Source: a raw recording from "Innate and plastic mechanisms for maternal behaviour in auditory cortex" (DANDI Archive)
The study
Mouse pups away from the nest emit ultrasonic distress calls, and virgin females can come to retrieve them while co-housed with a mother and litter. The authors imaged calcium in excitatory or inhibitory neurons of the auditory cortex of female mice while playing pure tones, pup calls and calls morphed in tempo, to ask how much of the cortex's sensitivity to pup calls is innate and how experience and oxytocin shape it.

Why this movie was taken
It is one of many recordings, made so that responses could be compared before, at and after first retrieval. Mouse NV43 (C57BL/6), a co-housed virgin tested for retrieval every 12 h, is still classed as naive, 24 h before she first retrieved pups. One grey panel shows in vivo two-photon imaging of excitatory neurons; a cell brightens as calcium rises with firing (indicator not recorded). Frequency sweeps were played; the session name suggests 64 and 12 kHz and a 150 ms interval, but sound times are not stored. The clip covers 59.14 s (232 frames, about 3.9 per second), from raw frames 170-403 of 420, with a 3-frame running mean (0.8 s), slight smoothing and fixed contrast. No motion or bleaching correction; scale not recorded; picture may be rotated or mirrored. It was not chosen for its content and may be uneventful.

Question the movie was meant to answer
Do excitatory cells in this field change brightness while sweeps are played, and if so which cells, when, and together or separately?

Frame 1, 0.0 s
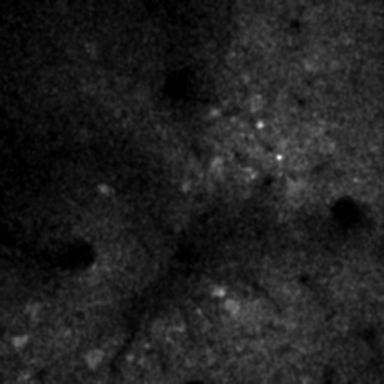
The tissue is the auditory cortex of a living female mouse, where excitatory neurons carry a calcium indicator. When such a cell fires, voltage-gated channels let calcium into the soma and dendrites, so the indicator brightens within a fraction of a second and fades as pumps and exchangers clear the calcium, usually over a second or so. In auditory cortex generally, excitatory cells respond sparsely and unreliably, each preferring certain frequencies or sweep directions, while local inhibition keeps firing brief. Here the sweeps ask which cells in this still-naive virgin respond, before she first retrieves pups.

At this moment the network looks mostly quiet. A few somata stand out from a dim, grainy neuropil of mixed dendrites and axons: a neighbouring pair beside the dark band, a lone cell across it, and a loose cluster in the brighter tissue. One frame cannot separate recent firing from high resting calcium or strong indicator expression. The two compact, intense spots are smaller than somata and may be processes or autofluorescent granules rather than active cells. Blood vessels, which lack indicator, probably make the round dark holes, and a vessel lying above the plane probably shadows the band, so dimness there need not mean silence.

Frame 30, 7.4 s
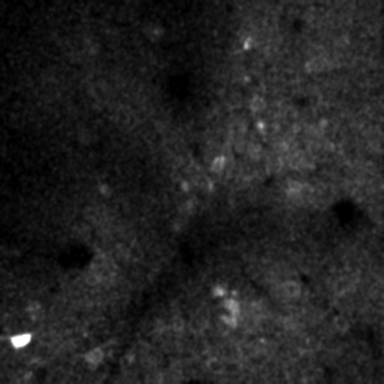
Excitatory cells here are firing in small groups at different times. Both cells of the pair beside the dark band have brightened by 1.3 s, one with a thin process lit beside it, probably a dendrite. A third soma touching them joins by 2.6 s. One of the trio flares again near 4.6 s, then all fade by 7.4 s. Several seconds of raised calcium suggest repeated bursts rather than one spike, perhaps driven by shared input, though light from one cell can spill into its neighbours.

As the trio fades, a separate soma near the field's edge, dim until 5.9 s, brightens steeply and saturates by 6.7 s, suggesting strong burst firing. Elsewhere activity is brief and scattered: two cells and a spot along the band's other side near 3.1-3.3 s, an elongated body beside them at 3.8 s, and thin processes in the brighter tissue near 1.0 and 6.1 s. The neuropil drifts by less than about 8%, so a focus change is unlikely to explain these separate flares. Without sound times, sweep-evoked and spontaneous firing look alike.

One of the two compact spots fades by 1.5 s and flashes again near 3.1 s, so it is probably an active process, not an autofluorescent granule.

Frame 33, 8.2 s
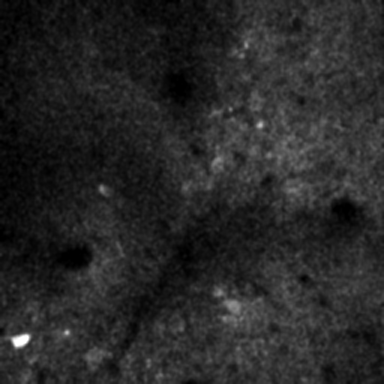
The whole neuropil brightens together, the first event in this recording that involves the tissue rather than a few cells. From about 7.5 s the mesh of dendrites and axons rises everywhere at once, by roughly 17% by 8.2 s. Many weak calcium signals in thin processes, driven by a shared input, would add up to this. It is what a sound arriving through the thalamus could produce, although one event cannot be tied to a sweep.

The lone cell first seen across the dark band brightens with it, and so does a punctum near the edge soma, more than doubling. Their rises may be true responses, partly mixed with light from the neuropil around them. Vessel profiles look slightly smaller or rounder because brighter tissue encroaches on their dark edges. The fine texture of the quiet tissue stays in place to within a pixel, so no large change of depth is detectable, though a small displacement is possible.

The trio goes on dimming through this rise, as expected if calcium is being cleared and these cells are not recruited. The edge soma remains saturated or nearly so, consistent with calcium still raised by its recent burst.

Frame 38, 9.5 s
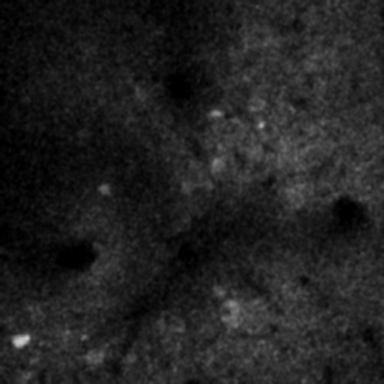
The field-wide neuropil rise peaks near 8.4 s and is gone by 9.5 s, so the input that drove it was brief. The small lone cell across the band peaks slightly later, near 8.7 s, and the punctum near the edge soma falls back with the neuropil.

Blood vessels then change: as the neuropil dims, the dark profiles of the left- and right-hand vessels grow, and both are still wide at 9.5 s. Widening that follows neuronal activity by a second or so is what neurovascular coupling produces; in mouse somatosensory cortex, sensory-evoked calcium signals in somata and neuropil are followed by arteriole dilation [PMC8270975]. Tissue near the left vessel and under the dark band also darkens, as more blood above it could absorb light [PMC12119086]. Brain displacement remains a weaker alternative.

The edge soma gives the best single-cell calcium decay. It falls progressively out of saturation from about 8.7 to 9.5 s while keeping its place and outline, as expected if bursting has stopped and pumps are clearing calcium.

A single rise of this kind cannot be assigned to a sweep, because the sound times are unknown.

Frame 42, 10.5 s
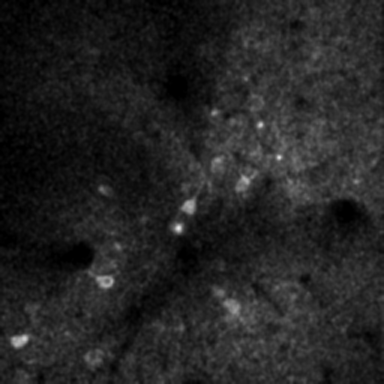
At least four excitatory cell bodies brighten within about a second, most likely because they fire nearly together. A compact body at the edge of the dark band and a pyramid-shaped soma next to it begin to rise at 9.7 s, another soma farther along the band by 10.0 s, and a ring-shaped soma beside the left-hand vessel by 10.2 s. All are much brighter by 10.5 s, though the running mean blurs their order and onset.

Fine anatomy emerges with the brightness: the pyramidal soma gains a tapering process, probably a dendrite, and the vessel-side soma shows a dark centre, probably its nucleus, from which many indicators are largely excluded. The quiet tissue around them keeps its texture, which argues against a large depth change, so shared or closely timed input is the better explanation.

The firing comes about two seconds after the neuropil rise, while the neuropil itself is back near baseline, so it is not part of that event. The vessels are at their widest near 10 s and begin to narrow, as expected when a brief dilation passes. The edge soma dims only slightly more, so its calcium clears slowly. Whether the group responded to a sound is unknown.

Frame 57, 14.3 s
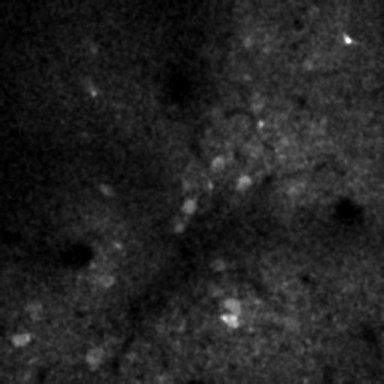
Excitatory cells that rose together are now clearing calcium at different rates, while others fire in turn. The soma beside the left-hand vessel peaks near 11.0 s, with a punctum close by at 11.3-11.5 s, then fades over about 2-3 s, as expected when pumps clear calcium after a burst. The compact body and pyramidal soma peak at about 11 s and decline more slowly. The soma farther along the band keeps rising to about 12.8-13.1 s and has dimmed by 13.8 s, so it probably fired longer.

Across the band, the trio becomes active again. Its middle cell, with a dendrite-like process running from it, is bright at 11.3-11.8 s and falls by 13.1 s. The cell touching it on the side away from the band is the third member seen in the first seconds; it rises from 13.1 s and is brightest at 14.3 s as its partner stays lower.

A distant spot with a thin process flares steeply from 13.6 to 14.1 s, as a firing neurite would. Fast rises and slower decays, at fixed places and at different times, are the signature of calcium rather than of a moving plane. The staggered peaks argue against one sustained synchronous response, and none can be tied to a sweep.

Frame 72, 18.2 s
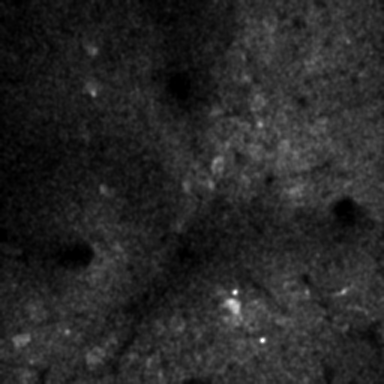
The two touching cells of the trio change in opposite directions, which suggests that each fires on its own schedule. The farther one dims from 14.3 to 15.6 s and beyond, as expected if calcium is being cleared after a burst, while the nearer one rises from about 16 s, peaks near 17.4 s and is still bright at 18.2 s.

A set of thin neurites lights up twice. A small spot beside the trio, a bead some distance from it and a distant pair of fibres all peak near 15.6-15.9 s, dip, and peak again at 17.7 s. They follow one another almost exactly, so they are probably parts of one arbor, or of several driven by the same input. The nearer trio cell joins only the second episode, so they need not be its own processes.

A soma far from the band jumps to a peak at 16.9 s and decays over the next second or two, a lone burst. The earlier-active cells along the band continue to fade, consistent with clearance.

From about 17.4 s the whole neuropil begins to brighten again, some ten seconds after the first such rise. A repeated input is therefore possible, but two events do not prove a rhythm.

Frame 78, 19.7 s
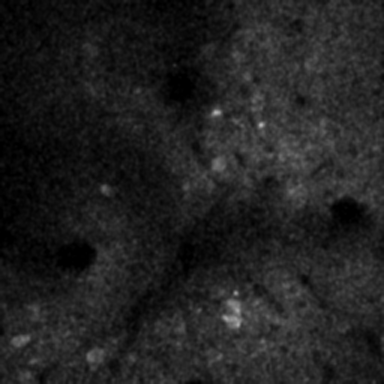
The whole neuropil peaks for a second time, at about 18.6 s, and falls back by 19.7 s. It repeats the earlier event in size, about 17%, in duration and in spread, some 10.2 s later. A brief common input, perhaps a sweep, probably drives both.

The same small elements take part. The small lone cell across the band peaks near 18.7 s, the punctum near the edge soma peaks and fades with the neuropil, and a small structure near the upper vessel brightens about half a second later, to roughly twice its level. Vessel profiles again widen as the neuropil dims, the right-hand one by about a third by 19.2 s, which fits a delayed dilation coupled to the activity.

The trio behaves differently. Its nearer touching cell fades steadily from 18.2 s through the neuropil rise, as expected if calcium is being cleared. The farther one stays dim until 19.5 s and then brightens sharply by 19.7 s, after the neuropil has returned to baseline, so it has probably just begun to fire on its own schedule. The distant neurites that lit up earlier also fade.

The regular repetition hints at sound-driven input to the tissue, while the trio's burst remains unassigned.

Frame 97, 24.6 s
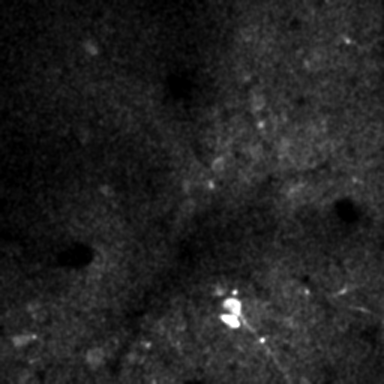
Three adjacent excitatory cells across the dark band now fire in turn, the clearest local sequence so far. The cell at the band side of the touching pair lights up by 20.5 s, peaks near 21.2 s and fades over the next few seconds, as expected when calcium is cleared after a burst. The pair member farther from the band peaks at 20.2 s, dips, then saturates by 22.0 s and stays very bright to 24.6 s, suggesting repeated bursting. Its partner stays dim until 23.6 s, then brightens steeply by 24.6 s. Shared input or coupling could link them, but chance ordering is possible.

On the band's other side, an elongated body and the pyramidal soma near it are both bright at 22.0 s and fade by 24.6 s, which suggests brief co-activity. The distant spot with a thin process flares again at 23.0 s.

A dendrite-like process appears as the partner flares, and the distant neurites that lit up near 17.7 s return with it. Back-propagating spikes could fill a dendrite with calcium, and the distant fibres may belong to an arbor that shares the same input. The surrounding quiet tissue does not change with them. The vessels, wide near 20 s, narrow again. The trio's bursts fall between the two neuropil rises, so no sweep link can be established.

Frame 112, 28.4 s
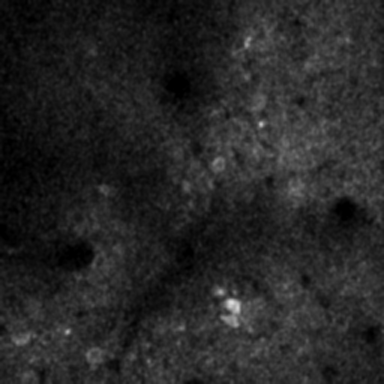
The touching pair across the dark band is coming down from its bursts, as expected when firing stops and pumps clear calcium. Both stay saturated to about 25.9 s. The farther cell, which flared first, then loses brightness faster by 26.6 s; both fade steadily and share only moderate brightness at 28.4 s, with the farther cell dimmer. This order fits their staggered firing, although saturation hid the true peaks. The third cell, on the band side, brightens modestly to about 26.6 s and then settles, so it does not follow the pair's decline.

The dendrite-like process and its bright bead fade ahead of the somata. Thin dendrites can clear calcium faster, but the bead fades in step with the distant neurites, so it may belong to that arbor rather than to the nearer cell.

The pyramidal soma across the band brightens briefly near 25.9 s, and a process in the brighter tissue beyond the upper vessel flares at 26.1 and 27.6 s, each a separate small event.

By 28.4 s the whole neuropil is rising again, for the third time and once more about ten seconds after the last. A drive that returns on schedule is unlikely to be spontaneous and probably reflects the sweeps.

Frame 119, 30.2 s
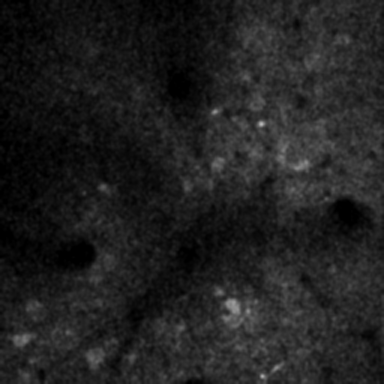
The neuropil reaches its third field-wide peak at about 28.8 s and falls back by 30.2 s, keeping an interval of roughly 10.2 s from event to event. Such regularity points to an external drive, most likely the sweeps, reaching many thin processes at once, although the sound times are not stored. The same participants respond: the small lone cell across the band and the small structure near the upper vessel brighten, and the punctum in the lower left peaks and fades with the neuropil.

Vessels follow the activity again. The right-hand profile is widening by 29.2 s and is near its maximum at 30.2 s, over a third larger in area than before, and tissue under the dark band darkens, as expected from a delayed rise in blood volume.

The touching pair across the band keeps losing calcium signal, and nothing indicates that either cell has burst again. The farther one dims to a faint arc by 30.2 s, probably its cytoplasm around a dark nucleus. These strongly active cells are therefore not recruited by the recurrent event.

A thin beaded neurite near the far edge and a crescent-shaped structure above the right-hand vessel brighten from about 30.0 s, after the neuropil has subsided, and are probably separate activity.

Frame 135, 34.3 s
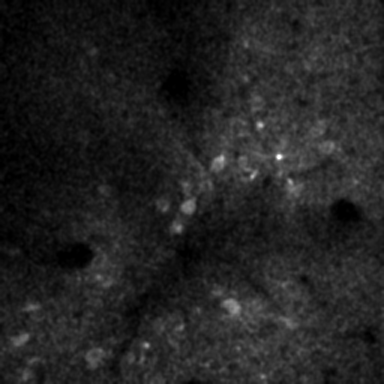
One excitatory cell on the upper side of the dark band fires for several seconds. Its soma brightens modestly by 31.0 s and peaks near 33.0 s, and a compact spot at its tip flares at 31.2 s, dips, becomes intense from 32.3 to 33.5 s and fades by 34.3 s. The spot could be calcium in the base of a dendrite, or another neurite crossing there. The beaded neurite near the far edge stays visible until 33.5 s.

After 33.5 s, the compact body and pyramidal soma along the band, a third small soma beside them, an intense spot and a short process brighten almost together. The first two cells and the spot also rose together near 10.5 s. The pattern of the quiet tissue shows no matching return, so a small group of neurons reactivated by shared input is the better reading, although a slight depth change cannot be excluded.

Across the band, the farther cell of the touching pair is almost lost and the nearer remains moderately bright, without a new flare. The crescent stays moderately bright near 32.3 s. The vessels narrow again after their widening. This group event falls between the regular neuropil rises, so it cannot be linked to the same drive.

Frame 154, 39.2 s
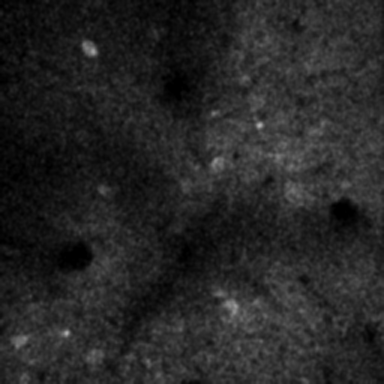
An excitatory cell standing alone, far from the dark band and near the field's edge, fires at least two bursts, giving the clearest single-cell calcium signal of this interval. Its soma goes from barely visible at 34.8 s to bright at 35.6 s, partly fades by 36.9 s, flares higher at 37.6-38.4 s, then dims by 39.2 s. Its outline holds and no other soma follows this course, so calcium entry and clearance explain it.

The cluster along the upper side of the band instead fades gradually from about 35.1 s and is nearly lost by 37.6 s, as clearance would predict after its shared burst. The intense spot and short process there vanish sooner, as thin processes often do.

Across the band, the touching pair's band-side neighbour brightens briefly at 35.1 s, and the nearer pair member has a modest flare with its dendrite near 37.4 s.

At the end the neuropil rises across the whole field for the fourth time, peaking near 39.1 s and again about 10.2 s after the last. The left vessel looks rounder only because brighter tissue encroaches on its edge. The lone cell is fading through this event, so it is not driven by it, whereas the neuropil probably responds to the sweeps.

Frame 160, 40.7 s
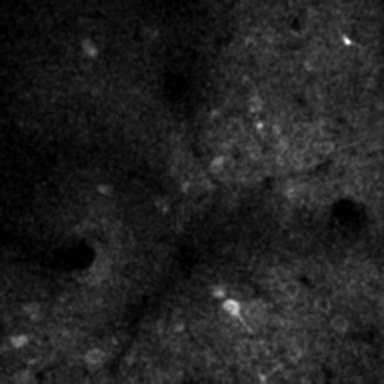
Blood vessels widen once more after the fourth neuropil rise, while a few excitatory cells and processes fire separately. The neuropil falls to baseline by about 40 s, and the right-hand vessel's profile reaches its largest size between 40 and 41 s, more than 40% above its earlier area. The sequence of activity first and vessel second has now repeated four times, as expected of dilation coupled to neural activity.

The distant spot with a thin process emerges at 39.9 s and saturates by 40.5 s, and a forked neurite near the far edge appears by 40.2 s. Both rise in an otherwise quiet tissue and are probably active fibres.

The nearer cell of the touching pair is the best somatic calcium signal. It changes modestly until 40.5 s, then brightens sharply by 40.7 s into a ring around its dark nucleus, with a thin dendrite-like process extending from it. Soma and process brightening together fit a burst whose spikes spread back into the dendrite, although that spread is not resolved here.

The lone cell far from the band keeps fading, consistent with clearance after its bursts. None of these single-cell events coincides with the neuropil peak, so none can be assigned to a sweep.

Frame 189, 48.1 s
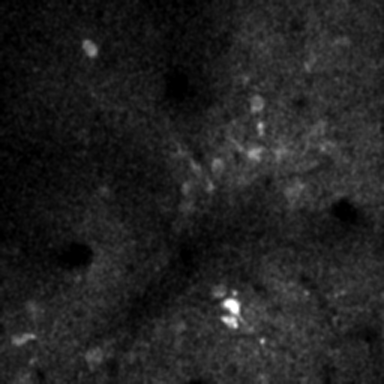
The three adjacent cells across the dark band are bursting again, on separate schedules. Their band-side member saturates by 42.0 s and fades by 45.6 s, as expected from calcium clearance. The nearer pair member is brightest at about 43.0 s and again at 44.5-45.0 s, declines by 46.9 s and flares steeply to 47.6 s. The farther one rises slightly at 44.0 s, then becomes very bright at 46.9-47.1 s while its partner is at its lowest; it dips and rises again at 48.1 s. The band-side cell leads as it did near 21 s, but the pair's order is reversed, which weakens the idea of a fixed chain.

The lone cell far from the band is bright by 42.0 s, peaks near 43.0 s and fades, with a second smaller rise at 46.1 s. Its co-activity with the band-side cell could reflect shared input or chance.

An elongated body along the band peaks near 44.3 s, and a ring-shaped soma above it rises within about 0.8 s to a peak at 46.3 s and decays over 2 s, a clear separate burst. The distant neurites near 43.5 s light up together with the nearer pair cell, perhaps through shared input. All this firing occurs between neuropil rises, so no sweep link can be shown.

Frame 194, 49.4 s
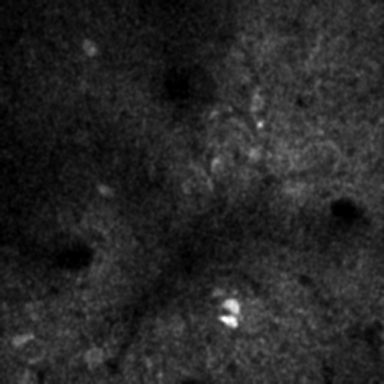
The neuropil brightens across the field for the fifth time, peaking at about 49.4 s and about 10.2 s after the fourth rise. It is somewhat weaker than the first three, about 11%, which could reflect adaptation or ordinary variability. The punctum in the lower left brightens early in the rise, and the right-hand vessel begins to widen, though its main dilation has followed about 1.5 s after each earlier peak. Faint curved neurites that emerge during the rise are probably part of the same activity. A drive this regular is most likely the repeated sweeps.

The touching pair across the dark band follows its own course. The farther cell brightens again between 48.1 and 48.6 s and stays near saturation until about 49.2 s, while the nearer one dims from about 48.9 s and is no longer saturated by 49.4 s. A further burst in the farther cell as calcium clears from the nearer one would fit; both are falling as the neuropil peaks, so neither is driven by it.

The dendrite-like process beside the pair and its bead fade by about 49.2 s together with the distant neurites. The lone cell far from the band also fades, consistent with clearance.

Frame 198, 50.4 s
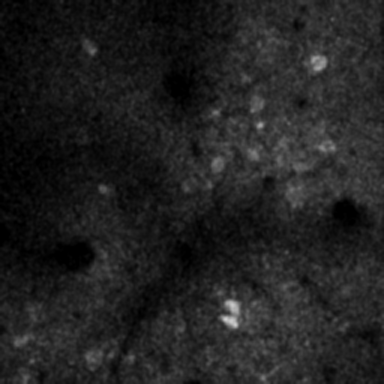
One excitatory cell far into the brighter tissue, beyond the right-hand vessel, begins to fire. Its soma shows only a faint outline at 49.9 s, jumps to a bright mottled disc by 50.2 s and brightens further by 50.4 s, roughly doubling within half a second. A step that steep in one cell, while neighbouring cells and the tissue texture hold, is best explained by calcium entering during a burst.

Around it the fifth neuropil rise is ending. The field-wide signal falls back towards baseline, the curved neurites fade, and the small lone cell across the band peaks near 49.7 s and declines, so it has again brightened slightly after the neuropil. The right-hand vessel's profile grows as the neuropil dims, in the same order as after every earlier rise, which fits a delayed dilation. The new cell starts about 0.7 s after the neuropil peak, so a late response to the same input is possible, but it has not joined any earlier neuropil rise.

Across the band, the touching pair dims gradually without a new flare, consistent with continued calcium clearance. A thin process near the lower edge also appears and is probably active separately.

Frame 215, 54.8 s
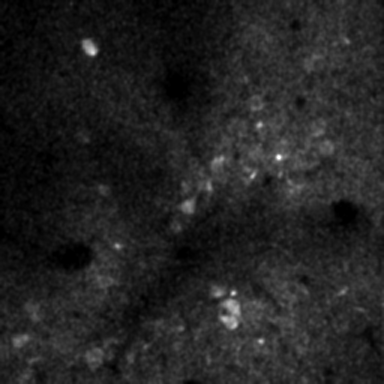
The lone excitatory cell far from the dark band fires another burst. It stays dim until 52.7 s, brightens sharply by 53.3 s, saturates at 53.8-54.0 s and is fading by 54.8 s, keeping its outline as in earlier flares. A second isolated soma, between it and the left-hand vessel, rises from 51.2 s, peaks at 51.7-52.0 s with a thin process and is nearly gone by 54.0 s, so the two peak about 2 s apart.

The cell beyond the right-hand vessel peaks at 50.7 s and has lost most of its extra signal by 51.5 s, a single brief burst with a rapid rise and slower decay. The distant spot with a thin process flares again at 52.2 s.

Across the band, the farther cell of the touching pair brightens again at 51.2-52.0 s while its partner stays lower, then declines, consistent with another burst and clearance.

From 54.0 s the compact body, the pyramidal soma, an intense spot, a short process and a punctum beside the left vessel emerge almost together, much as several did near 34 s. With the quiet tissue unchanged, this is more likely a small group firing together again than a returning depth. The vessels, widest near 51 s, narrow meanwhile. No sweep link can be shown for these cells.

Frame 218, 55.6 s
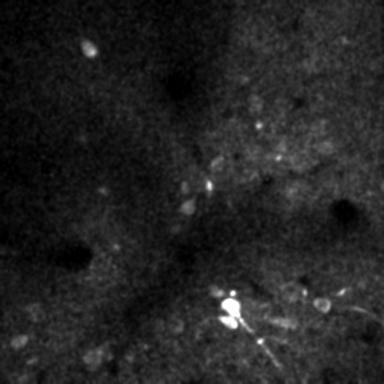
Both cells of the touching pair burst again, this time almost together. The farther cell is nearly saturated by 55.0 s; its partner brightens most by 55.3 s, and both are saturated by 55.6 s, though the running mean blurs that short lag. Their band-side neighbour hardly changes, so the steep rise belongs to these two cells and not to the plane.

A process extends from the nearer cell through the bead already visible at 54.8 s. Back-propagating spikes could load a dendrite with calcium. The bead, however, has brightened since before the soma's burst and has followed the distant neurites more closely than the soma throughout, so it may lie on a fibre that crosses the dendrite. Those neurites and a ring-shaped soma among them brighten over the same frames, which suggests shared input to cells and fibres on this side of the band.

An elongated body across the band also peaks near 55.3 s, while the intense spot there fades. Several elements are therefore active together, yet the neuropil as a whole changes by only a few percent, unlike the regular field-wide rises.

The lone cell far from the band keeps dimming, consistent with clearance after its burst. No sweep link can be shown.

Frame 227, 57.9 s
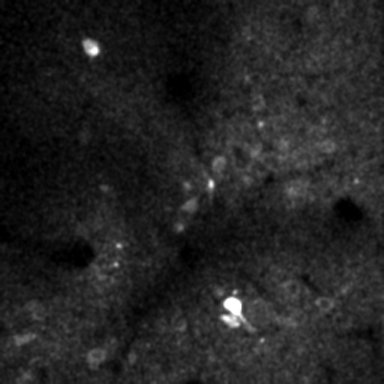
The nearer cell of the touching pair keeps its calcium high after the shared burst, while the neurites around it fall. Its soma stays saturated to 57.9 s, although saturation would hide a slow decline. The farther cell dips by 56.1 s, partly recovers near 56.6 s and is patchy by 57.9 s, consistent with clearance interrupted by a little more firing.

The process loses its far end first, and its bead peaks near 56.1 s and then dims. Thin dendrites can clear calcium faster than the soma, but the distant neurites, an elongated structure and the ring-shaped soma fade over the same second or so. Shared input to this group that then stops would account for all of them; a small tissue displacement at about 56 s, under a pixel sideways, may add to the change.

The lone cell far from the band, still dimming at 56.1 s, brightens a little by 56.6-56.8 s and then more strongly from 57.3 to 57.9 s, which suggests two closely spaced bursts. Puncta beside the left-hand vessel and the elongated body along the band brighten near 57.9 s, independently of the pair. The neuropil stays near baseline until about 57.6 s, so these events lie outside the regular rises.

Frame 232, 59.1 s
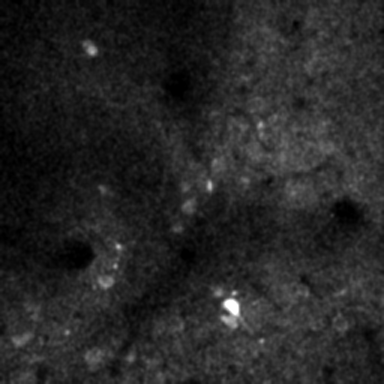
As the clip ends, the whole neuropil is brightening for the sixth time, about 10.2 s after the fifth rise. The tissue is still climbing at 59.1 s, and the punctum in the lower left rises with it, so the regular input that probably reflects the sweeps has most likely returned.

Most recently active cells are losing calcium signal. The lone cell far from the band fades steadily from 57.9 s but keeps its outline, consistent with clearance after a brief burst. The farther cell of the touching pair also dims. Its partner is still bright, but its saturated area shrinks and its process thins by 59.1 s, so its calcium is probably falling too.

Beside the left-hand vessel, a soma emerges at 58.1 s as a ring around its dark nucleus, peaks near 58.6 s, then dims slightly, together with the puncta next to it. It is the cell that burst near 11 s, so it has probably fired again. The distant neurites rise briefly at the same time.

Over the clip, several cells fired mostly separately, with the touching pair and the lone cell the strongest, while the neuropil followed a steady rhythm of its own. Without sound times, a link between that rhythm and the sweeps remains an inference.

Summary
Excitatory neurons of the auditory cortex report firing as calcium enters and the indicator brightens; pumps and exchangers then clear it over seconds. Two kinds of activity run side by side in this naive virgin.

The first is collective and regular. The whole neuropil brightens by about 11-17% for 1-2 s, peaking near 8.4, 18.6, 28.8, 39.1 and 49.4 s and rising again at the end, a steady interval of about 10.2 s. Blood vessels follow: the right-hand profile grows by 37-46% in area and the left by 22-32%, 1-1.8 s after each peak, and tissue under the dark band darkens. This is the order expected of neurovascular coupling [PMC8270975], with absorption by extra blood [PMC12119086].

The second is sparse and irregular. Three adjacent cells across the band burst repeatedly: all three at 1.5-5 s, in turn at 20-25 s, alternating at 42-49 s, with the touching pair together at 55.6 s. The lone far cell flares at 16.9, 35.6, 37.9, 43.0, 53.8 and 57.9 s. A soma at the edge saturates near 6.7 s. The quiet tissue keeps its texture to within a pixel sideways, and no return to earlier planes is detectable, though small depth shifts cannot be excluded.

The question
Yes, excitatory cells change brightness while sweeps are played. The strong somatic bursts are mostly separate and do not repeat every 10.2 s: the touching pair changes in opposite directions (22.0 and 46.9 s), and the lone far cell fires alone. Small groups do fire together, notably along the band near 11, 34.6 and 54.8 s. The event that all parts of the field share is the neuropil rise. Its fixed interval makes sweep-evoked input the likeliest cause, and a tone recording from another mouse in the study shows a comparable rhythm of about 5.1 s. A small lone cell near the left vessel, a punctum near the edge soma and a structure near the upper vessel brighten with all five complete rises, the cell partly through light from the neuropil around it. Sound times are missing, so the link is an inference, and a displacement or instrument event locked to the same clock is not excluded.

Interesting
1. The tissue follows a clock that its most active cells ignore. Sweeps may drive many thin axons and dendrites below the firing threshold of most somata, while the bursting cells are spontaneous or tuned to something else. I am confident of the rhythm and fairly confident that it is sound-driven. Aligning raw frames with stimulus triggers, and a silent control, would test it.

2. The vessels widen after every neuropil rise. Functional hyperaemia is likely, since activity leads and vessels follow; sound-locked brain movement is the rival. Labelled plasma and an activity-independent second fluorophore would separate them. It matters because dilation also dims nearby cells.

3. The compact body, the pyramidal soma and a spot light up as a similar set near 3.1, 11, 34.6 and 54.8 s. The quiet tissue does not recur with them, so a reactivated group is likelier than a recurring depth. Volumetric imaging would settle it.

4. A spot, a bead and distant neurites flash in near-perfect step (correlation 0.93-0.95), sometimes without the nearer pair cell. They may be one arbor or co-driven fibres; tracing them in three dimensions would show whether the bead lies on that cell's dendrite.

